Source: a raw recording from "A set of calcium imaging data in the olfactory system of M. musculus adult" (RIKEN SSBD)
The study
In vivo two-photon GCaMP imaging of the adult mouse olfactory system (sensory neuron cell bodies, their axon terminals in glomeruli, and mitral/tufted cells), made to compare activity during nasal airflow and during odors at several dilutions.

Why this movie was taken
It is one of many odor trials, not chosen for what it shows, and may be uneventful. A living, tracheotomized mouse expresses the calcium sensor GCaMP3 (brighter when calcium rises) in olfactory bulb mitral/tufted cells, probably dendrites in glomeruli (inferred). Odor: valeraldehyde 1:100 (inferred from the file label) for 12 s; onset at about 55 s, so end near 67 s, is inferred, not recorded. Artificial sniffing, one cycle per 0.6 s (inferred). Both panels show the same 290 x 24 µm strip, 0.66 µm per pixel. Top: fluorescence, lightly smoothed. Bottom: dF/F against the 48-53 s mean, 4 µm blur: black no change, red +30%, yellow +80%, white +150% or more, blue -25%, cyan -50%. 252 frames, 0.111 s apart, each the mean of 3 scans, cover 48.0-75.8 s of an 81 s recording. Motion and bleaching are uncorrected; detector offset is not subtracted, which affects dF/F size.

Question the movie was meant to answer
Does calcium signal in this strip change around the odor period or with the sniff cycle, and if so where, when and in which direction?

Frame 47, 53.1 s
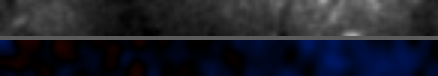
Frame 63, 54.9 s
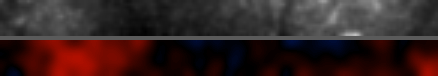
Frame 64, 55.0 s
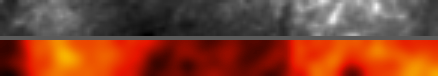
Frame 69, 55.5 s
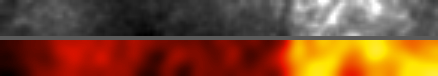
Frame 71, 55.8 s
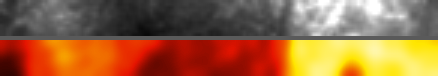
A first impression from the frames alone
Odor appears to move only the fainter glomerulus earlier in the sniff; the brighter one keeps its resting phase. Seen: the brighter neuropil peaks at about 52.8 and 54.6 s at rest, then at 55.2, 55.8, 57.0, 57.5, 62.3 and 66.5 s during odor, and is high again at 75.6 s. All lie near one unbroken 0.6 s grid, so its sniff phase seems unchanged. The fainter neuropil peaks at about 53.0 s at rest, which would predict a peak near 55.4 s, but its first odor peak comes near 55.1 s. It then peaks almost with its neighbor, and by 75.8 s is back near its resting grid. The notes reported a smaller lag but not which glomerulus moves. Inference: the fainter tufts' resting rhythm may come from late, mitral-like or inhibition-shaped activity, or from movement, while odor drives an early sensory volley. Odor would then replace their timing rather than scale the resting rhythm. The frame time of 0.11 s and the inferred sniff period limit precision.

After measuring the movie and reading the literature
Odor shifts one glomerulus's sniff timing more
In 4 of 4 trials in one strip of one mouse, odor moved the sniff-locked calcium peak of a dim, probable olfactory glomerulus about 0.19 s earlier in the 0.6 s sniff cycle but its bright neighbor only about 0.05 s, and the dim one then went back to its resting timing.

At rest, two neighboring patches of olfactory bulb neuropil, probably glomeruli, brighten once per 0.6 s artificial sniff but at different moments. The faint left one peaks about 0.19 s after the bright right one in the main trial. Valeraldehyde brings them almost together. The first reader asked which one moves. I fitted the sniff rhythm on one continuous clock before, during and after odor.

First, what could not be tested: the movies carry no sniff trace, no other odor, no no-airflow control and no cell label, so the cause stays open. All four trials show the same pair in one animal.

Mostly the faint one moves, in 4 of 4 trials: its peak comes 0.174-0.215 s earlier, the bright one's 0.040-0.065 s, and the middle strip's 0.016 s or less. Cut into tiles, all 43 usable faint tiles advance at least 0.122 s and none of 55 bright tiles exceeds 0.080 s. So the bright glomerulus does not keep its phase exactly. Afterward the faint one is back within 0.022 s in 4 of 4; the bright one stays early by 0.051 s in one trial and 0.025 s in another.

Simple artefacts do not explain it. A pump slip would move all regions together. A simulated rhythm of fixed phase, averaged like these frames, gives at most 0.037 s of false shift. Removing fitted displacement keeps the faint glomerulus's resting phase but lowers its amplitude 9-32%, so motion may contribute a little. Subtracting nearby dark tissue leaves the shift.

The interpretation is partly supported. Odor does not merely enlarge the faint glomerulus's resting rhythm, which would keep its phase. But replacement is not shown: an early odor rhythm added to the late one fits equally, because subtracting the rest rhythm changes the odor phase by only about 0.02 s. Airflow, inhibition and mitral or tufted origin are inferences.

One extra detail repeats in 4 of 4 trials. On the first odor sniff the faint glomerulus rises 0.067-0.086 s before its neighbor; from the second it trails. A second measure agrees, and simulated timing error reaches only 0.026 s. A lower odor threshold in the faint glomerulus could explain it.

The main effect is probably familiar. The likely source, Iwata and colleagues, Neuron 2017, could not be opened; from memory it reports glomerulus-specific airflow phases that odor shifts. The nearest paper I opened, PMC7378796, describes sniff-locking but, in the passages read, no odor phase shift. I score it as a well-measured new case of a known kind.

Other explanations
1. Clock slip or reset at odor: against, M barely moves and L returns to its grid. Under 3%. M may hold scattered R light, so it is not fully independent.
2. Tissue movement makes L's rest rhythm: mostly against. Fitted L displacement at rest is at most 0.3 displayed px (0.2 um) at sniff frequency; regressing it out keeps the phase (0.360/0.024/0.424/0.299 against 0.378/0.019/0.431/0.300 s). In its favor: regression also lowers L's rest amplitude by 9-32% (0.0069/0.0058/0.0069/0.0055 to 0.0047/0.0044/0.0052/0.0050), and apparent L x displacement in odor is 0.9-1.0 px, which I attribute to response shape without proof. Maybe a minor contributor; about 5% as cause.
3. R light leaking into L in odor: against, subtracting the dark gap leaves the shift (rest 0.24-0.29, odor 0.038-0.045 s), and L rises before R at the first sniff. About 5%.
4. L late at rest through inhibition, or mitral rest timing with tufted odor timing: compatible, untested. About 25% as contributor.
5. Early odor rhythm added to an unchanged late rhythm: fits as well as replacement. About 45%.
6. Sensor kinetics or nonlinearity: could explain R's small shift, probably not L's 104-129 degrees (inference; not simulated).

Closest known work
Nearest opened: PMC7378796 (passages): sniff-locking and preferred phases of sensory and projection neurons; cites Iwata for sniff-locked population calcium and phase advance with faster flow. Same: sniff phase by glomerulus or cell. Different: no rest-to-odor phase shift in the passages read.
Nearest overall, NOT opened (not in open PMC): Iwata et al. 2017; from memory, the same phenomenon. Left as possibly new: only this pair's numbers and the first-sniff order reversal, both unchecked against it.
PMC8059884 (opened in passages): glutamate input with glomerulus- and odor-specific latencies and patterns that decorrelate over repeated sniffs, the closest lead for the reversal; no resting phase compared in the passages read.
PMC6597857 (opened in passages): artificial inhalation, two-photon; clean-air responses too rare to compare latencies.
PMC13116878 (opened in passages): cites Iwata for airflow responses in about 50% (sensory axons) and 80% (mitral dendrites) of glomeruli; no phase shift.
PMC3610170 (opened in passages): M/T signal modulated by breathing without odor.
PMC12236928 (opened in passages): early-sniff activation and odor identity; no matching result.

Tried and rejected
Tested and rejected as main cause: clock slip, tissue motion, leaked light, saturation (3-4% of R pixels removed), black clipping, frame averaging and noise. Averaging 3 scans into 0.111 s frames treats both regions alike, and in simulation cannot make L's shift; R's shift of 0.040-0.065 s lies only just above that simulation's maximum of 0.037 s, which used L's weaker rhythm. The strip and window are excerpts: other glomeruli and the time before 48 s were not seen. Single peak frames are too coarse at 0.11 s. Sliding phases near odor onset and offset are distorted by the step and unused; R's rhythm nearly vanishes at 67-70 s. The first motion script crashed and was redone by another method.

